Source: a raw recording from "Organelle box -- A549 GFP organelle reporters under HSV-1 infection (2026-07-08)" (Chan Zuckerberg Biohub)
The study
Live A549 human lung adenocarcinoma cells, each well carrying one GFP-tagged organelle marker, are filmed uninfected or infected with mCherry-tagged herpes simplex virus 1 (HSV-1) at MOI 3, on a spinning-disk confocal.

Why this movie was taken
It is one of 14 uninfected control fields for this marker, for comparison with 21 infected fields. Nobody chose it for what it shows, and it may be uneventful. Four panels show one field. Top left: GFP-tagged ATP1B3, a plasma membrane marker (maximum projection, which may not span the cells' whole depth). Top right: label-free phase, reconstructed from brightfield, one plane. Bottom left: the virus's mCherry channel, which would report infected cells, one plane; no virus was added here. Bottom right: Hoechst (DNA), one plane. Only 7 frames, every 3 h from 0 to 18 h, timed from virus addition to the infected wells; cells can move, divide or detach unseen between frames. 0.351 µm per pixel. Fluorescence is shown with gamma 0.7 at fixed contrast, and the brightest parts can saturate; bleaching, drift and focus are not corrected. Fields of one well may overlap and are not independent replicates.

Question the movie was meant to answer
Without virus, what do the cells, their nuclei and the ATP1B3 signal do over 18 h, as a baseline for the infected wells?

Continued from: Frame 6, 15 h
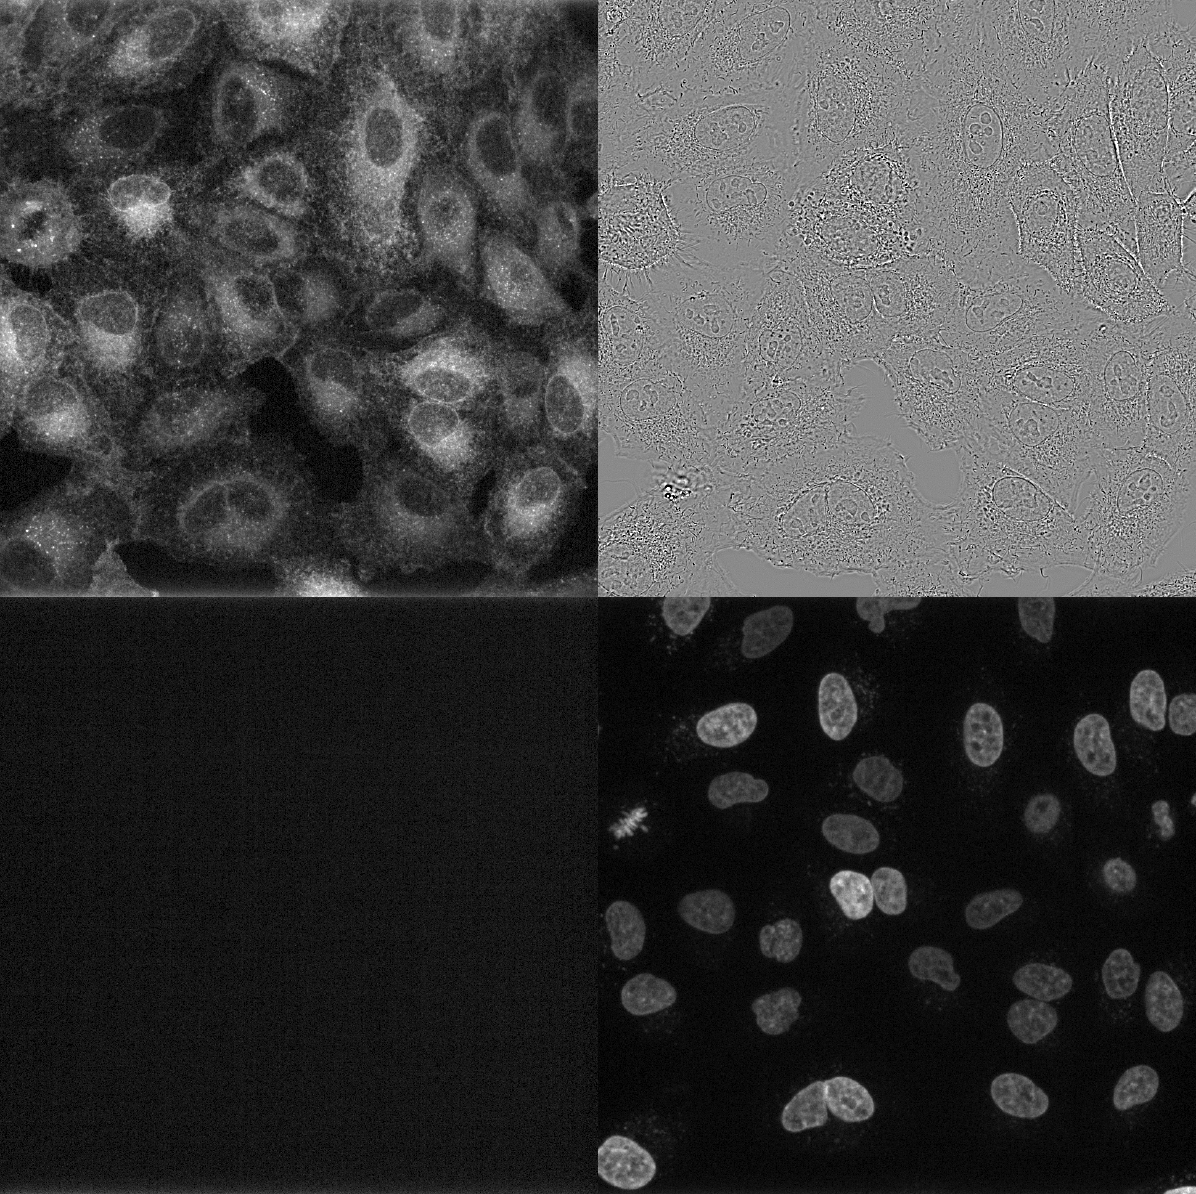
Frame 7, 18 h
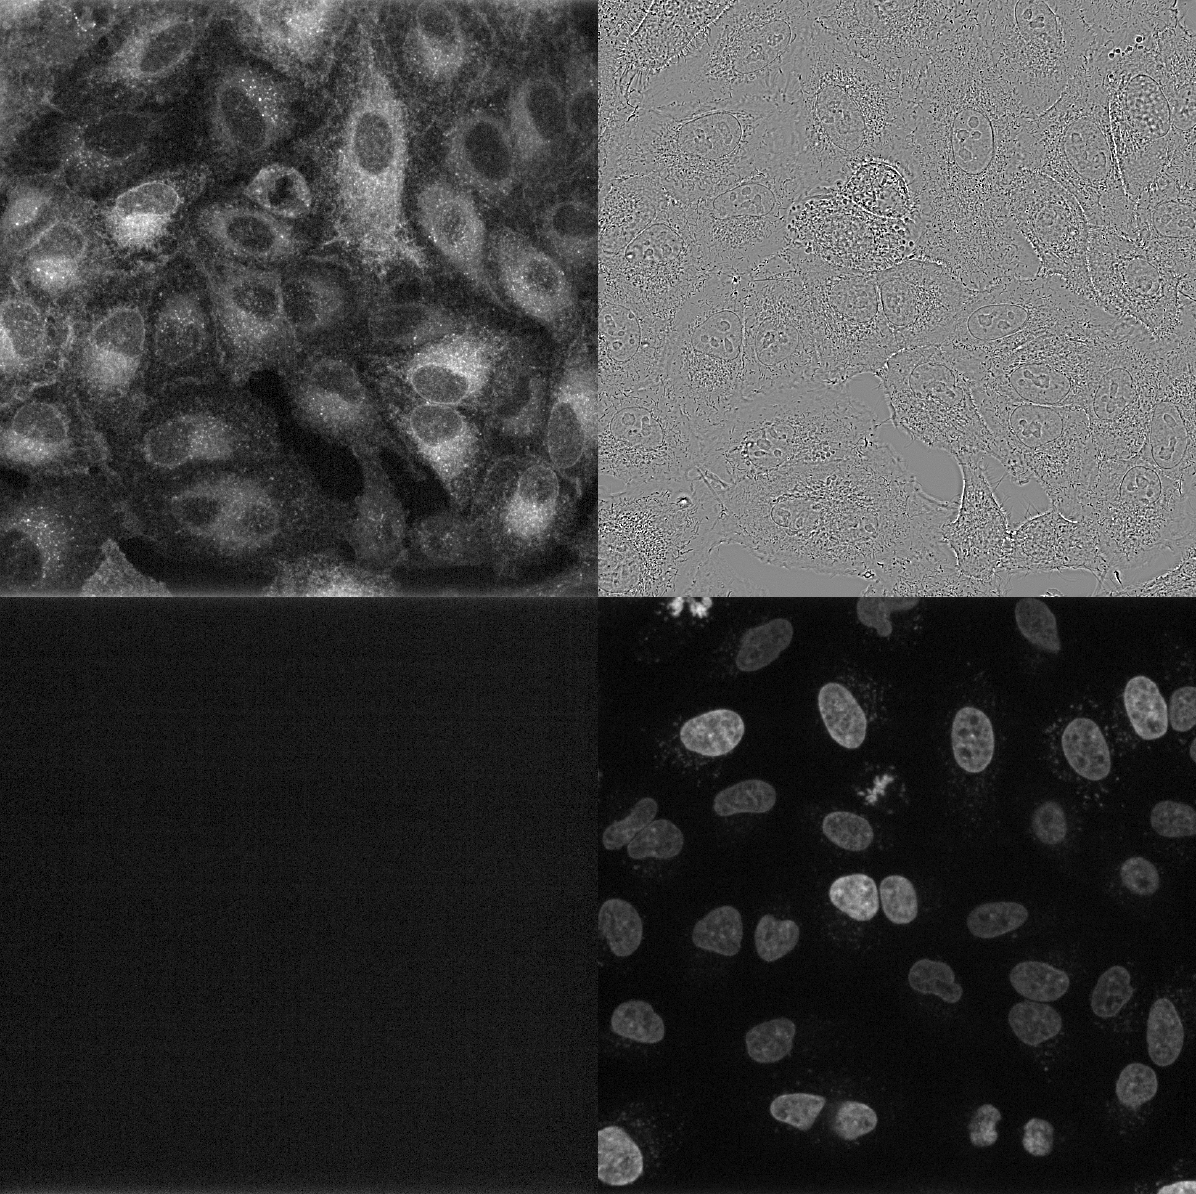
Cells are still cycling at the end of the film. The left-edge cell that was in metaphase has probably divided: two abutting interphase nuclei lie there, and the cells have flattened with their retraction fibres gone. The large nucleus at the lower right has given way to two small, bright ones in compact daughters, reopening gaps nearby. A cell above the centre has rounded up; its ragged, condensed chromosomes fit prometaphase, and ATP1B3 rings them. Condensed chromosomes at the upper left edge suggest another mitosis.

In the presumed binucleate cell, the nuclei have moved slightly apart within one hazy ATP1B3 pool, with no line between them. This strengthens the binucleate reading and suggests the earlier line was two apposed nuclear envelopes.

mCherry stays empty. The baseline is therefore migration, repeated mitotic rounding and respreading, with ATP1B3 both perinuclear and peripheral. Rounding or gaps in infected wells need not mean viral damage unless division is excluded.

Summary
A549 cells without virus form a patchy sheet that migrates, divides and fills its own gaps. ATP1B3, a β subunit of the Na⁺/K⁺-ATPase, is known to leave the ER only with the catalytic subunit [PMC8192048]. Here it marked contacts and ruffled edges, plus a perinuclear pool that probably includes Golgi and ER.

From 0 to 6 h the cells mainly migrated, one nucleus by about 34 µm in 3 h, and I saw no clear mitotic figures. A DNA thread joined two nuclei at the sheet's lower edge from 0 h, was stretched from 16 to 34 µm by 3 h and was last seen at 6 h. By 9 h these nuclei abutted in what was probably one binucleate cell.

From 9 h cells rounded, condensed their chromosomes and later respread, with mitotic figures at 9, 12, 15 and 18 h. About nine divisions are inferred, mostly from paired smaller nuclei replacing large ones. Nuclei in view, edges included, rose from about 30 to 38. Cell-free area fell from about a quarter of the field to about a tenth or less, though new gaps reopened beside late divisions.

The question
The movie answers it partly. The cells stay attached, move and divide; nuclei stay mostly smooth or lobed, with condensed chromosomes only in mitotic cells (9, 12, 15 and 18 h); and mCherry stays empty throughout. ATP1B3 is both peripheral and perinuclear. It surrounds the chromosome region of mitotic cells and rims many interphase nuclei, measurably from 0 h and only slightly more by 15–18 h.

Two other uninfected fields also filled gaps and showed mitoses, first clearly at 6 h. The quiet start therefore recurs, possibly as recovery from handling, but 9 h is not a fixed onset. In all three, median nuclear Hoechst fell by roughly 40% while cytoplasmic Hoechst puncta increased, so neither change alone indicates virus. One infected field instead lost cover from 3 h onward, its cells rounded and mCherry rose.

The movie does not show division timing, since 3 h gaps hide most cytokinesis, or true surface ATP1B3 abundance, because projection depth, focus and bleaching are uncontrolled. I saw no clear cell death, but loss between frames cannot be excluded. Rates need the remaining controls.

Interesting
1. The bridged nuclei come back together after 6 h and share one outline through 18 h. Furrow regression is a known outcome of unresolved chromatin bridges [PMC8699595], or the cell was already binucleate. Binucleation is likely; the mechanism is uncertain. Filming every 5 min with a membrane marker, plus anillin or lamin labelling, would tell.

2. ATP1B3 dims as a whole rather than visibly moving inward. Its median over the cells fell about 30% by 12–18 h. Sharp contacts faded roughly in proportion, and the typical perinuclear pool did not brighten, even though several daughters have strong pools. The two other uninfected fields ended 17–23% dimmer. Bleaching, focus or dilution by growth could each contribute. Wells imaged only at 0 and 18 h, full z-stacks and surface biotinylation would separate these.

3. Two adjacent cells above the centre share granular phase texture and, at 0 h, Hoechst about half as bright as the typical nucleus. At 18 h one is in prometaphase and the other in interphase. If they are sisters, their cycles have diverged; kinship is a guess. The others dim over time and these do not, so by 15–18 h the lower nucleus matches the rest. Slower dye entry, dye efflux or nuclear height could explain the early difference. Lineage tracking with a FUCCI reporter and an efflux inhibitor would separate these.

